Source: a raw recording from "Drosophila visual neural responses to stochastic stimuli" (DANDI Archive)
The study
The authors manipulated ion channel expression in single neuron types of the fly's motion-detection circuit and asked how input timing relates to the speed tuning of direction-selective T4 (light edges) and T5 (dark edges) cells.

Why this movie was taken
It is one of many recordings, chosen without regard to what it shows, so it may be uneventful. By its label (T4T5_GC6f_CacRNAi) it is a genetic control: cac RNAi transgene with no target cell type. A living female's optic lobe was imaged by two-photon microscopy (930 nm); T4 and T5 express GCaMP6f, brighter as calcium rises. Left: fluorescence, fixed contrast. Right: dF/F against each pixel's 25th percentile in this clip, -100% (black) to +694% (white), dim pixels damped. Each of 195 frames averages 4 raw frames (about 0.31 s at the stated 13 Hz; the header's 3 Hz is taken as an error), covering 0-59.69 s, raw frames 1-780 of 12762. Visual stimuli were used in the session, but what was shown here and when is not stored. Stripes or uniform flicker are probably stray stimulus light. Frames appear already motion-corrected; 223 raw frames were moved back, so black margins and jumps can occur. No bleaching correction; scale and orientation unknown.

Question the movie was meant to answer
Does T4/T5 calcium signal change over this minute in a control fly, and if so where and when?

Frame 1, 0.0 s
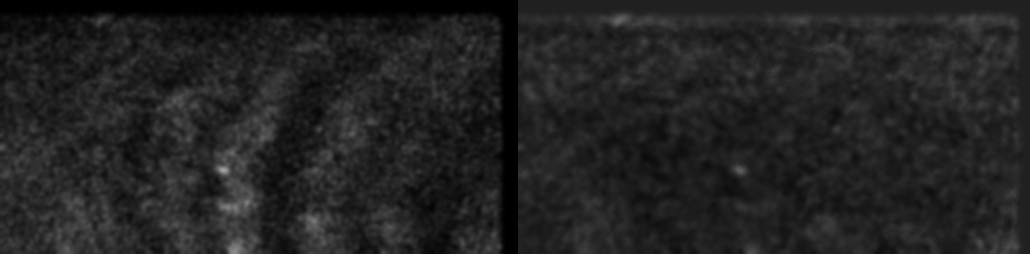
T4 and T5 cells are the fly's first direction-selective neurons, T4 for moving light edges and T5 for moving dark ones. From other work, T4 dendrites lie in the innermost medulla layer and T5 dendrites in the outer lobula. Each cell compares differently timed inputs from neighbouring points in visual space, and its axon ends in one of four lobula plate layers according to preferred direction. Excitation opens voltage-gated calcium channels, and GCaMP6f reports the resulting calcium, smoothed over several hundred milliseconds. The RNAi targets cacophony, the main presynaptic calcium channel, but with no cell type targeted, input timing should be normal. This fly therefore sets the baseline against which altered input neurons are compared.

At the start the population is mostly quiet. GCaMP6f outlines faint, slanting bands of neuropil separated by a darker gap, probably T4/T5 arbors beside tissue with few labelled processes, though I cannot say which layers these are. Nearly all of it sits close to its own low baseline. One small spot in the central band stands above baseline in dF/F, so it is probably a terminal or a few neurites with raised calcium; a single noisy frame cannot separate spontaneous activity from a response to an unrecorded stimulus.

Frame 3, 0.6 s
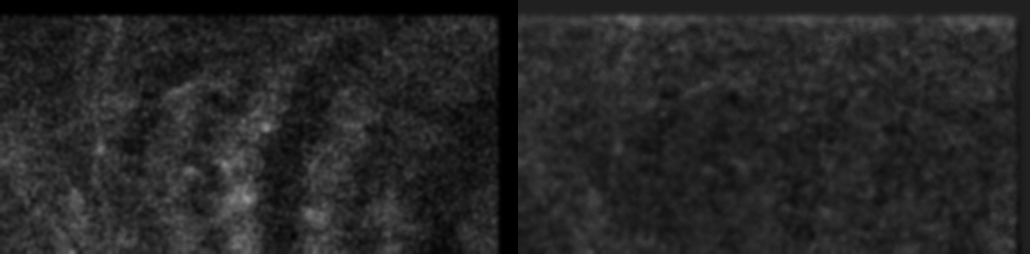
The small spot in the central band loses its excess GCaMP6f signal within about 0.6 s, weaker at 0.3 s and nearly back to baseline in dF/F by 0.6 s. If this was calcium in a terminal or a few neurites, the fall would fit channels closing, calcium being pumped out and buffered, and GCaMP6f releasing it over a few hundred milliseconds.

Movement of the living brain is an equally good explanation. Thin curved outlines and a broader band edge appear together at 0.3 s in tissue well away from the spot, then fade or change by 0.6 s as a different fine arc appears. Such whole structures coming and going probably reflect the brain shifting in depth, which in-plane registration cannot undo, so the spot may simply have left the imaging plane.

The main neuropil bands keep their arrangement and stay near baseline, so no coordinated T4/T5 response is evident yet.

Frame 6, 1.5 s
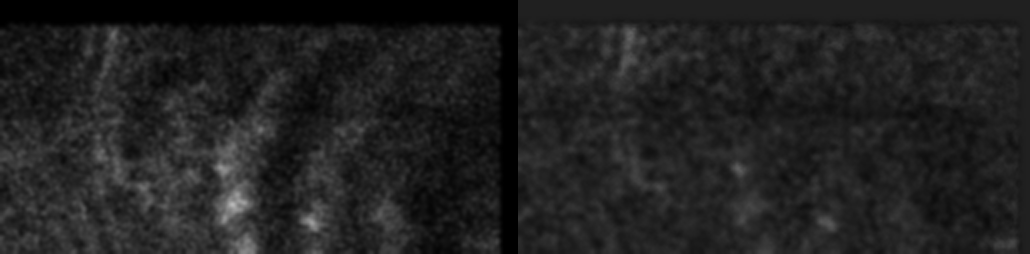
T4/T5 calcium stays near baseline apart from small local rises, while the image jumps and returns. At 0.9 and 1.2 s, alignment leaves almost half of the field's height empty or dim; by 1.5 s the familiar slanting bands are back. The jump comes and goes without intermediate positions, and the central band and dark gap are recognisable during it. A sudden muscle pull could do this, but no muscle is visible, and a slip in frame alignment fits at least as well.

During the jump, dF/F rises along the central band and in a pair of short strands in the neighbouring tissue, and both gains are largely gone from those places by 1.5 s. They probably reflect imperfect alignment or brighter neurites at a slightly different depth.

After the bands return, small spots in the two bands flanking the dark gap sit modestly above baseline. These could be terminals with raised calcium, or a slightly different depth; their persistence in stable tissue would favour calcium.

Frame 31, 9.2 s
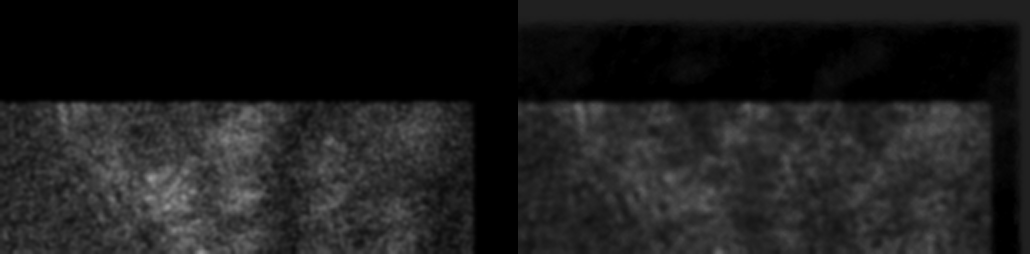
T4/T5 neurites show small local calcium rises, fall quiet, and then brighten together from 8.3 s. By 2.8 s the central band brightens along much of its length and a spot across the dark gap, already raised at 1.5 s, roughly doubles its usual signal. The spot is lost by 3.4 s, while the band fades more gradually and is dim by 8.0 s. A separate spot on the band's edge keeps its place and stands out again at 5.8 and 6.8 s. Such slow, independent changes at fixed sites fit calcium in single terminals or small neurite groups. Depth drift still competes for the band, because a curved outline in neighbouring tissue appears with it.

At 8.3 s GCaMP6f signal rises within one sample in the curved part of the central band and in a cluster of neurites beside it, while the tissue is still in its usual place. The image jump begins only at 8.9 s, so misplaced baselines cannot explain this onset. Signal in several other flies of the dataset also rises between about 8 and 10 s, so a shared visual stimulus probably drives it. The dark gap brightens too, so part of the gain is probably diffuse stimulus light or out-of-focus neuropil.

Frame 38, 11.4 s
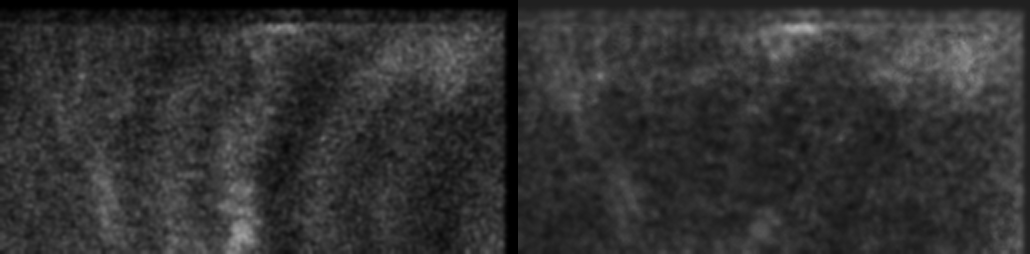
T4/T5 activity subsides along most of the central band and then appears at one end of the neuropil. The image stays at its new offset until about 10.8 s, almost unchanged from sample to sample, and nears its usual position by 11.4 s. Such a fixed offset could be a held posture or an alignment slip; the frames do not separate them.

GCaMP6f is raised along the central band and in patches of the flanking bands at 9.5 s, then falls back over roughly 1.5 s, as calcium clearing after brief activity would. The dark gap has also brightened, reaching about twice its 8.0 s level, so diffuse stimulus light or out-of-focus neuropil probably adds to the signal. A slender process in neighbouring tissue changes outline, so some depth change is also possible.

At 11.4 s, the curved end of the central band and a broad patch across the gap brighten in both fluorescence and dF/F. Another control fly brightens at the same end of its neuropil at the same time, which favours a shared visual stimulus reaching T4/T5 cells there. Frequent empty margins may exaggerate dF/F at this edge.

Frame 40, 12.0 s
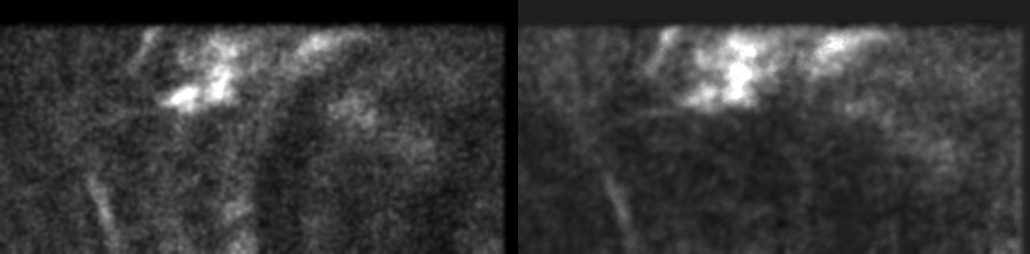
T4/T5 cells at the curved end of the neuropil become strongly active, and the activity starts to travel along the bands. The bright rim becomes an irregular cluster beside the central band by 11.7 s, and by 12.0 s the bright zone has moved further along the neuropil, joined by the curved end of the central band and a patch across the gap. T4 and T5 map visual space column by column [PMC5582866], so a stimulus crossing the eye would excite neighbouring columns in turn. Another control fly shows the same advance from the same end within the same second, so the stimulus is the likely cause.

A plane sweeping through tilted tissue could also shift bright outlines. Against that, the slender process and the dark gap nearly hold their places, and the rest of the central band stays dim until the bright zone reaches it. The new strand and fine process next to the cluster are probably neurites of the active cells, brightened by the same calcium rise, although a small depth change could contribute.

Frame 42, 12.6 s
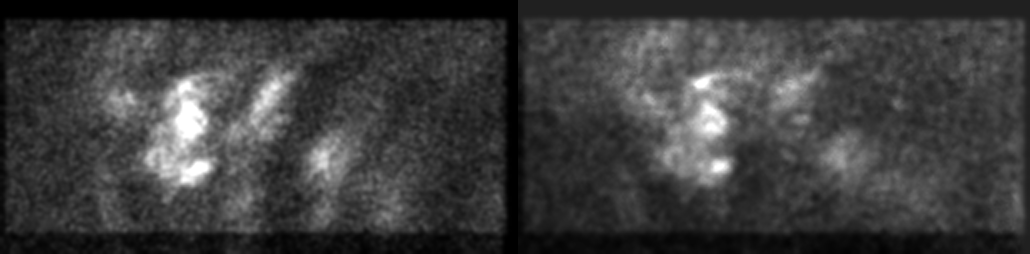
A wave of T4/T5 calcium sweeps along the neuropil, probably as a visual stimulus crosses the retinotopic map. The bright cluster beside the central band advances to a chain of lobes between 12.0 and 12.6 s, at about a third of the field's height per second. The central band follows in the same direction, and across the gap a compact spot at 12.3 s broadens into a patch by 12.6 s. Separate bands advancing together across a gap that keeps its place fit neighbouring columns being excited in turn.

The front lies farther along the flanking band than along the central band, so columns viewing the same point are probably aligned on a tilted line across the neuropil.

The slender process dims, and the image shifts slightly at 12.3 to 12.6 s, so some movement is mixed in. It does not explain a front that advances through all bands at similar speed, or the matching front in another control fly. The lobes probably mark clusters of active terminals or dendrites, with part of their contrast coming from denser arbor.

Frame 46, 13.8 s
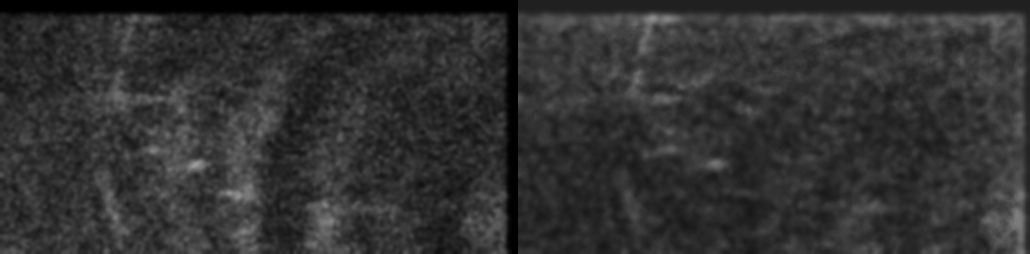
The calcium wave passes on and T4/T5 cells recover behind it. The chain of lobes is lost first where the wave arrived first: by 12.9 s the lobes near the curved end have shrunk into a cluster farther along, and by 13.2 s mainly a compact spot and a few strands remain. At any one place along the central band the signal stays above half its peak for only about 0.6 to 0.9 s, as expected when columns are excited briefly in turn and then extrude calcium.

The compact spot nearly holds its place from 13.2 s, loses most of its GCaMP6f signal by 13.5 s and leaves a faint remnant at 13.8 s. The slender process stays recognisable throughout, which argues against a large change of depth. Fine strands leading toward the cluster outlast it, perhaps because calcium clears more slowly there or because they were brought slightly into focus.

The central band and dark gap re-emerge near baseline. Across the gap, the patch fades and a spot farther along brightens briefly at 13.5 s, consistent with the last part of the wave.

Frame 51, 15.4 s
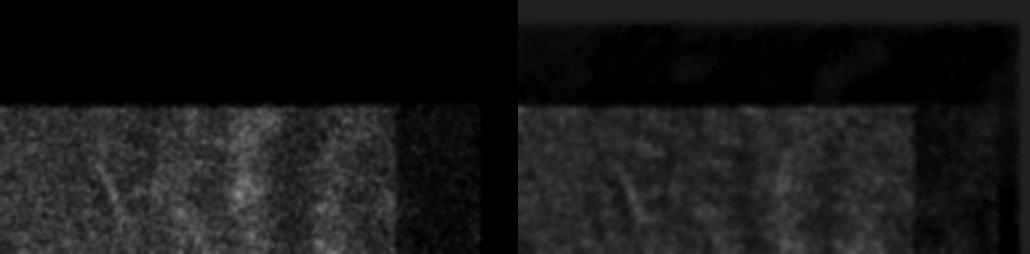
The T4/T5 population settles into a quiet state for about a second after the wave. The small bright spots beside the central band are gone or nearly so by 14.2 s, and the strand in neighbouring tissue fades more gradually through 14.8 s. Calcium clearing from recently active neurites could dim both, with a small depth change as the alternative.

From 14.2 to 14.8 s the bands on both sides of the dark gap are clear, yet dF/F is nearly flat there. The brighter stretch of the central band is therefore probably denser arbor or more GCaMP6f at rest, not a calcium rise.

At 15.1 and 15.4 s large margins lose data, so their low dF/F is not inhibition. The slender process blurs at 15.1 s, when one sample mixes two image positions, and is clear again at 15.4 s, so its brief loss need not mean a change of depth. The faint dF/F strip bordering the gap at 15.4 s could be slightly misplaced band tissue; coordinated activation is not evident.

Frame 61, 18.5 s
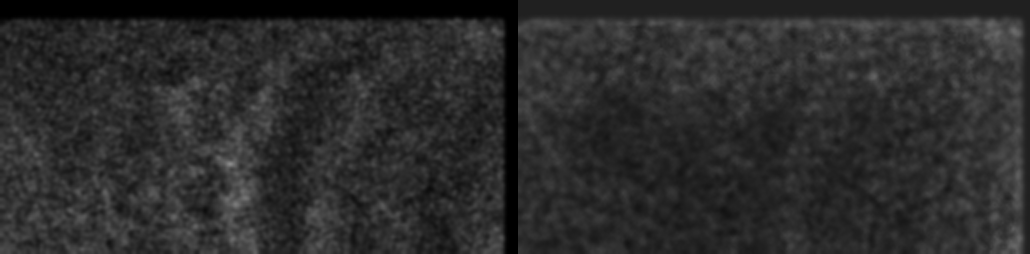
T4/T5 calcium stays near baseline while the image repeatedly jumps and returns. Tissue is near its usual position at 16.0 s, offset in most samples from 16.3 s through 17.8 s, and back by 18.5 s. The offsets take two recurring values with no gradual path between them, which looks at least as much like alignment slips as like movement of the brain. The central band, dark gap and flanking band stay recognisable once aligned, so the imaging plane probably changes little. Some depth change remains possible: the slender process is lost by 16.0 s, and a short strand beside the curved part of the central band is clearer at 18.5 s without a matching dF/F rise.

The best calcium candidate is a small spot in tissue beside the central band. It holds its place at 16.9 and 17.5 s, slightly above baseline, blurs at 17.8 s and is gone by 18.5 s. A terminal or neurite could be briefly active there, but the gain is small. The mild dF/F excess along the field's margins at 18.5 s probably reflects baselines lowered by frequent empty frames, not activation.

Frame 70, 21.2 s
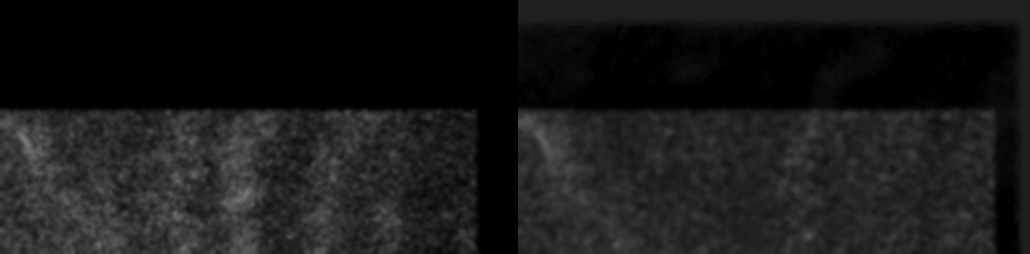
T4/T5 cells stay quiet for nearly two seconds of fairly stable tissue, and the image then jumps again. From 18.5 to 20.3 s the central band, dark gap and flanking band keep their arrangement with nearly flat dF/F, so no coordinated response is evident. A small spot on the central band's edge fades at 19.1 s and is sharp again at 20.3 s, with hardly any dF/F gain, so it is probably resting GCaMP6f passing in and out of focus.

A second slender process, farther from the bands than the one seen earlier, is diffuse at 19.4 s and sharp at 20.3 s. At 20.9 s it looks doubled, with the earlier process visible again below it; at 21.2 s it is mainly single. Calcium could brighten such neurites, but the changes in outline favour a slow depth change. A small ring-like profile beside the central band appears only in the offset image at 20.9 s. The weak dF/F strip over the gap probably reflects imperfect alignment, as at 15.4 s.

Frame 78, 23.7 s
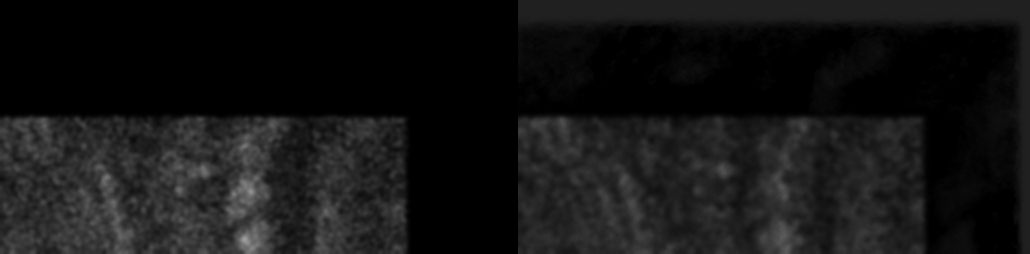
A stretch of the central band gives one of the better candidates for brief local T4/T5 activity, although depth change is not excluded. Its GCaMP6f signal is about a third higher by 22.2 to 22.5 s and is back near its earlier level by 23.1 s, while the band and dark gap keep their places in the offset image. The band across the gap does not brighten, so calcium entering a few neighbouring neurites could explain this local rise. The rise does not travel along the band, and no matching event is evident in the other flies then, so it is probably spontaneous or a response particular to this fly. However, parallel strands sharpen beside the outer slender process at 22.5 s and are lost by 22.8 s, so depth may also be changing.

The tissue is near its usual position at 23.4 s with nearly flat dF/F, then offset again at 23.7 s. The two bright lobes in the central band are then probably resting arbor, because the band's overall fluorescence has not risen. The strand nearer to it is the earlier slender process, recovered.

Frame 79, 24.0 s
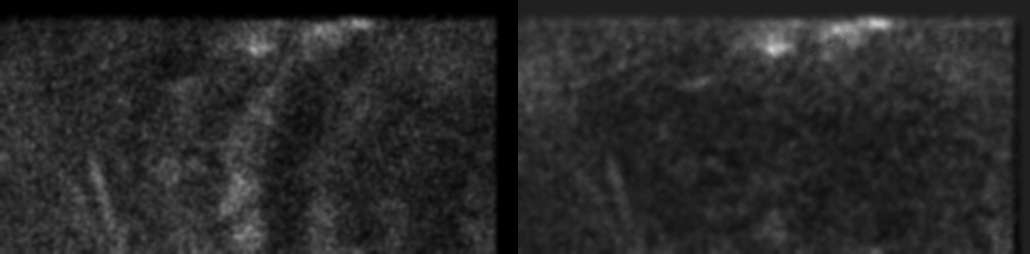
T4/T5 cells at the curved end of the neuropil begin to respond again: the end of the central band and a compact patch beside it now carry raised GCaMP6f signal. Both are bright in fluorescence as well as dF/F, so baselines lowered by frequent empty margins cannot be the whole explanation. The region was out of view at 23.7 s, so the onset is unseen in this fly. Other flies of the dataset also brighten between about 23.4 and 24.3 s, one control fly at this same end of its neuropil, which makes a shared visual stimulus the likeliest cause. It is also where activity began at 11.4 s, as if a stimulus were entering the same part of visual space again.

The two band lobes remain visible while their dF/F falls, leaving only a faint excess in the lower one, as expected of resting arbor. The slender process persists, and most other tissue is near baseline: the response is confined to columns at one end of the map.

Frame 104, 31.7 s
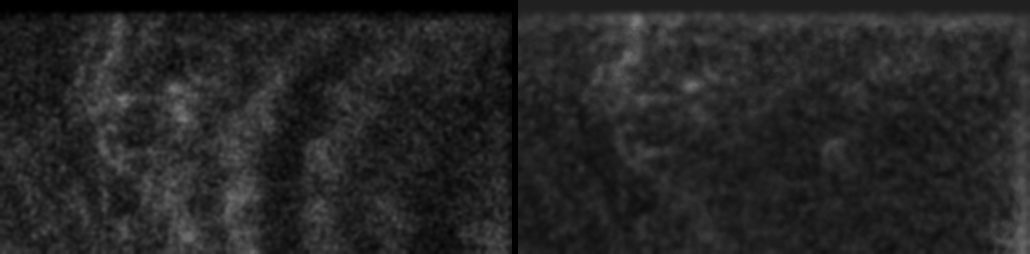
A second, weaker calcium wave runs along the T4/T5 neuropil in the same direction as the first, and the tissue then returns to rest. From 24.0 s the bright patches move away from the curved end: by 24.6 s they lie well along the neuropil as clustered, bead-like spots, and by 25.2 to 25.5 s beads beside the central band, a sharp spot on its edge and patches in the flanking band are all bright. Another control fly shows the same advance over the same two seconds. The loss of the first patches is therefore better read as activity moving on to neighbouring columns than as failed persistence.

The beads shrink by 26.5 s and are nearly lost by 27.7 s, slower than after the first wave, so lingering calcium or a weak sustained drive is possible. The curved end of the central band brightens again, modestly, near 27.1 s.

From 28.3 s the image shifts slightly to and fro and a branched, looping outline appears in neighbouring tissue, probably neurites at a slightly different depth. The flanking band's curved stretch is raised near 29 s and fades by 30.5 s, but this coincides with that shift. By 31.7 s the main bands are close to baseline.

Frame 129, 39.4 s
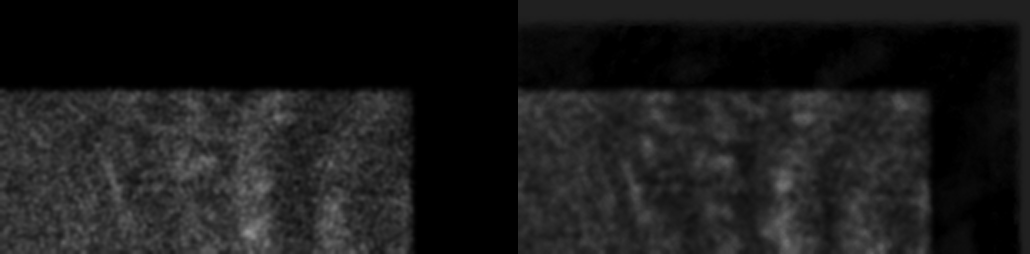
A strong calcium wave crosses the T4/T5 neuropil in the opposite direction to the earlier ones. GCaMP6f rises from 32.6 s beside the central band and in its straight part. By 33.8 to 34.2 s lobed patches are bright beside and within the central band, in the flanking band and in a rounded area beyond it, while the dark gap stays in place. Between 34.2 and 35.7 s the bright zone moves along the central band to its curved end, leaving the straight part dim. Another control fly shows the same reversed travel at the same time. A stimulus crossing the retinotopic map the other way would do this.

The beside-band patch starts before the central band's front, and thin strands leading to it brighten with it, probably neurites of the active cells. The slender process returns too, so depth may still shift a little.

The central band's straight end behaves differently: it brightens through the wave, peaks at 36.9 s and falls near baseline by 38.5 s with the bands in place, which fits slower local calcium entry and clearance. By 39.4 s the image is offset again; modest dF/F spots there are unreliable.

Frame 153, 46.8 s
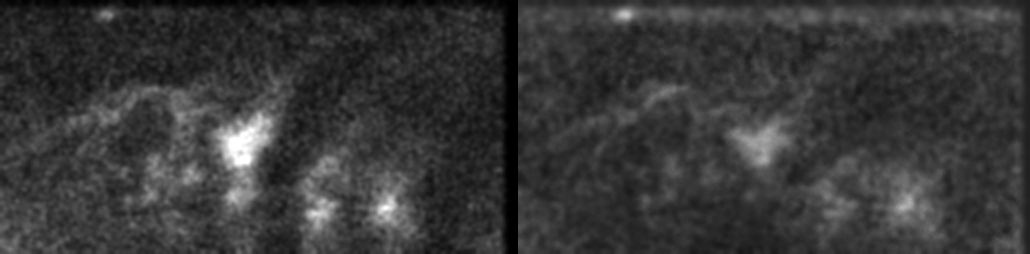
T4/T5 cells stay quiet for several seconds and then a new calcium wave starts at the straight end of the neuropil. From 40.6 to 45.5 s, including brief image jumps, the central band, dark gap and flanking band stay dim, with little dF/F gain. At 45.8 s a compact patch low in the flanking band more than triples its GCaMP6f signal within one sample. The central band follows at 46.5 s, and by 46.8 s an intense wedge fills part of it while the flanking patch fades and the tissue beyond brightens. The gap keeps its place and stays comparatively dark. This order matches the start of the wave near 34 s. Other flies brighten at the same time, and one control fly at the same end of its neuropil, so a visual stimulus re-entering that part of the map is the likely cause.

The image is offset from 45.8 to 46.5 s, but the flanking patch stays at one site across the jump, so it is not produced by it. An arching strand in neighbouring tissue appears with the wedge: probably a neurite brightened by calcium, or one brought into focus. The spot at the field's margin predates this rise, and its dF/F is unreliable there.

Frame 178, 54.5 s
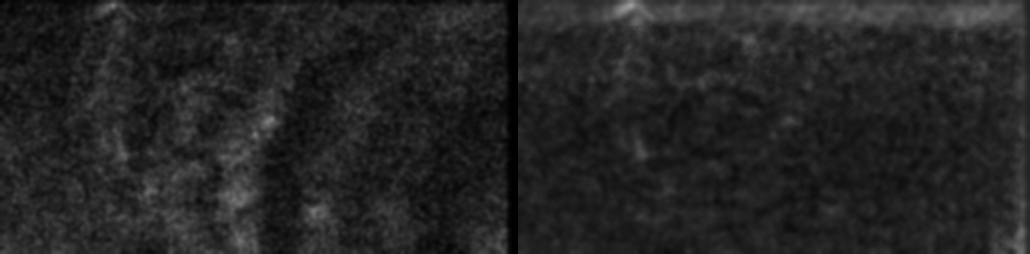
The calcium wave travels along T4/T5 neuropil to the curved end, and a weaker, stationary rise follows. The wedge moves steadily up the central band between 46.8 and 47.7 s, reaching the curved end by 47.7 to 48.0 s at about a third of the field's height per second. The flanking band carries a parallel front, lagging in position by much the same distance as in the earlier waves although the direction has reversed. That points to a fixed tilt of the retinotopic map rather than a delay between bands. The same travel in another control fly makes brain movement an unlikely cause.

From about 48.6 s a milder rise appears in the central band with bead-like spots beside it, and in the flanking band's spot, which doubles by 49.8 s and is back near its earlier level by about 52.6 s. These sites do not advance, so they may reflect a different stimulus, local activity or slow calcium clearance. The tissue is in its usual place then, although strands in neighbouring tissue keep changing and a small depth change is possible. The main bands are near baseline by 54.5 s.

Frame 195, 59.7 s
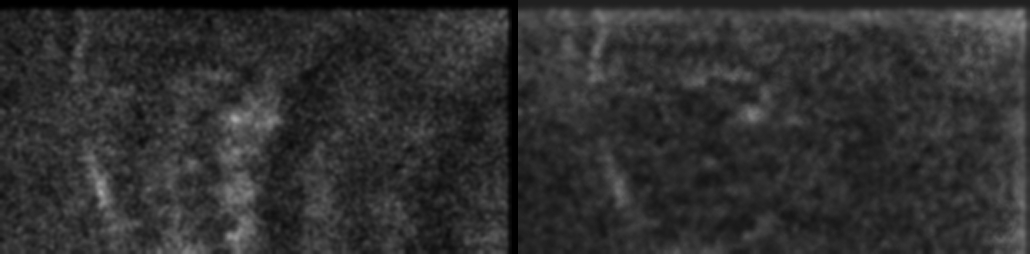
T4/T5 neurites probably take part in another brief, multi-band calcium rise, but this one does not travel clearly along the neuropil. Through 57.2 s the central and flanking bands are dim, with only weak dF/F. By 57.8 s, GCaMP6f signal is raised in the central band, a strand beside it and patches across the gap, while the gap stays darker. At 58.8 s the central band is brightest in both fluorescence and dF/F, although an image offset cuts off its curved end. By 59.7 s only a small excess remains there; the rest of the band is visible but near baseline, so it is probably resting arbor.

This diffuse pattern, with the slender process sharpening by 58.8 s, resembles the rise at 8.3 to 10.8 s about 49 s earlier rather than the four travelling waves. The mild stationary rises near 2.8 and 50 s are separated similarly, so the visual protocol probably repeats at about that interval. Several other flies also brighten between 58 and 60 s. Image offsets from 58.2 to 59.4 s and a small depth change could still add to the apparent gain.

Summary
T4 and T5 cells compare differently timed inputs from neighbouring points in visual space, T4 for light and T5 for dark edges, and are arranged in a retinotopic, columnar map [PMC5582866]. Excitation admits calcium, which GCaMP6f reports over several hundred milliseconds. With no cell type targeted by the cac RNAi, this circuit should work normally.

For most of the minute the labelled neuropil stayed near baseline, its slanting bands separated by a dark gap. Four waves of raised calcium then crossed it. At 11.4-13.2 s and, more weakly, 24.0-25.8 s, activity travelled from the curved end of the bands toward the straight end. At 33.5-36.0 s and 45.8-48.0 s it travelled the opposite way. Fronts moved at roughly 0.2-0.4 of the field's height per second, and any one site in the central band was active for about 0.6-0.9 s. Weaker rises that did not travel occurred near 2.8, 8.3-10.8, 22.2-22.5, 48.6-51 and 57.5-59 s.

The image also jumped repeatedly between recurring offsets. These could be brain movements or alignment slips, and strands in neighbouring tissue suggest some real depth change, especially at 28-32 s.

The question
Yes: T4/T5 calcium changes, in brief waves that recruit neighbouring columns in turn across several bands. The best evidence is the ordered travel through parallel bands while the gap keeps its place, and the timing in other flies. Four of five other recordings brighten near two or more of the same times, and one control fly (another subject, same genotype) shows all four waves with the same directions. Random brain movement would not recur at the same moments in different animals, so the waves are very probably driven by the visual stimulus, although its timing is not stored.

Limits remain. Scale, layer and stimulus are unknown, the wave positions are smoothed by 0.31 s sampling, dF/F is unreliable along the margins, and small depth changes probably alter the size of some rises. The rise at 22.2 s has no counterpart in the other flies and could be spontaneous or an artefact.

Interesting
1. The waves may be alternating light and dark edges. Diffuse background is higher after the waves near 12 and 34 s and falls around or after those near 24 and 47 s, a trend shared by other flies. One other control responded mainly near 12 and 34 s, and a fly with altered Mi1 mainly near 24 and 46 s. Confidence is low to moderate. Test: align the full recording to stimulus logs and record with T4- or T5-specific drivers.

2. The map is probably tilted across the gap. As each well-resolved wave crosses mid-neuropil, the front in the flanking band lies about a sixth to a fifth of the field's height nearer the straight end than in the central band, for both directions of travel (12.6, 34.8, 47.1 s). A fixed positional offset explains this; a delay would reverse sign. Confidence is moderate. Test: map receptive fields in both bands.

3. The protocol probably repeats about every 49 s. The rises at 2.8 and 50 s, and at 8.3-10.8 and 57.5-59 s, are separated by about that interval. Confidence is moderate, with little more than one cycle seen. Test: check whether the four waves recur in order later in the recording.

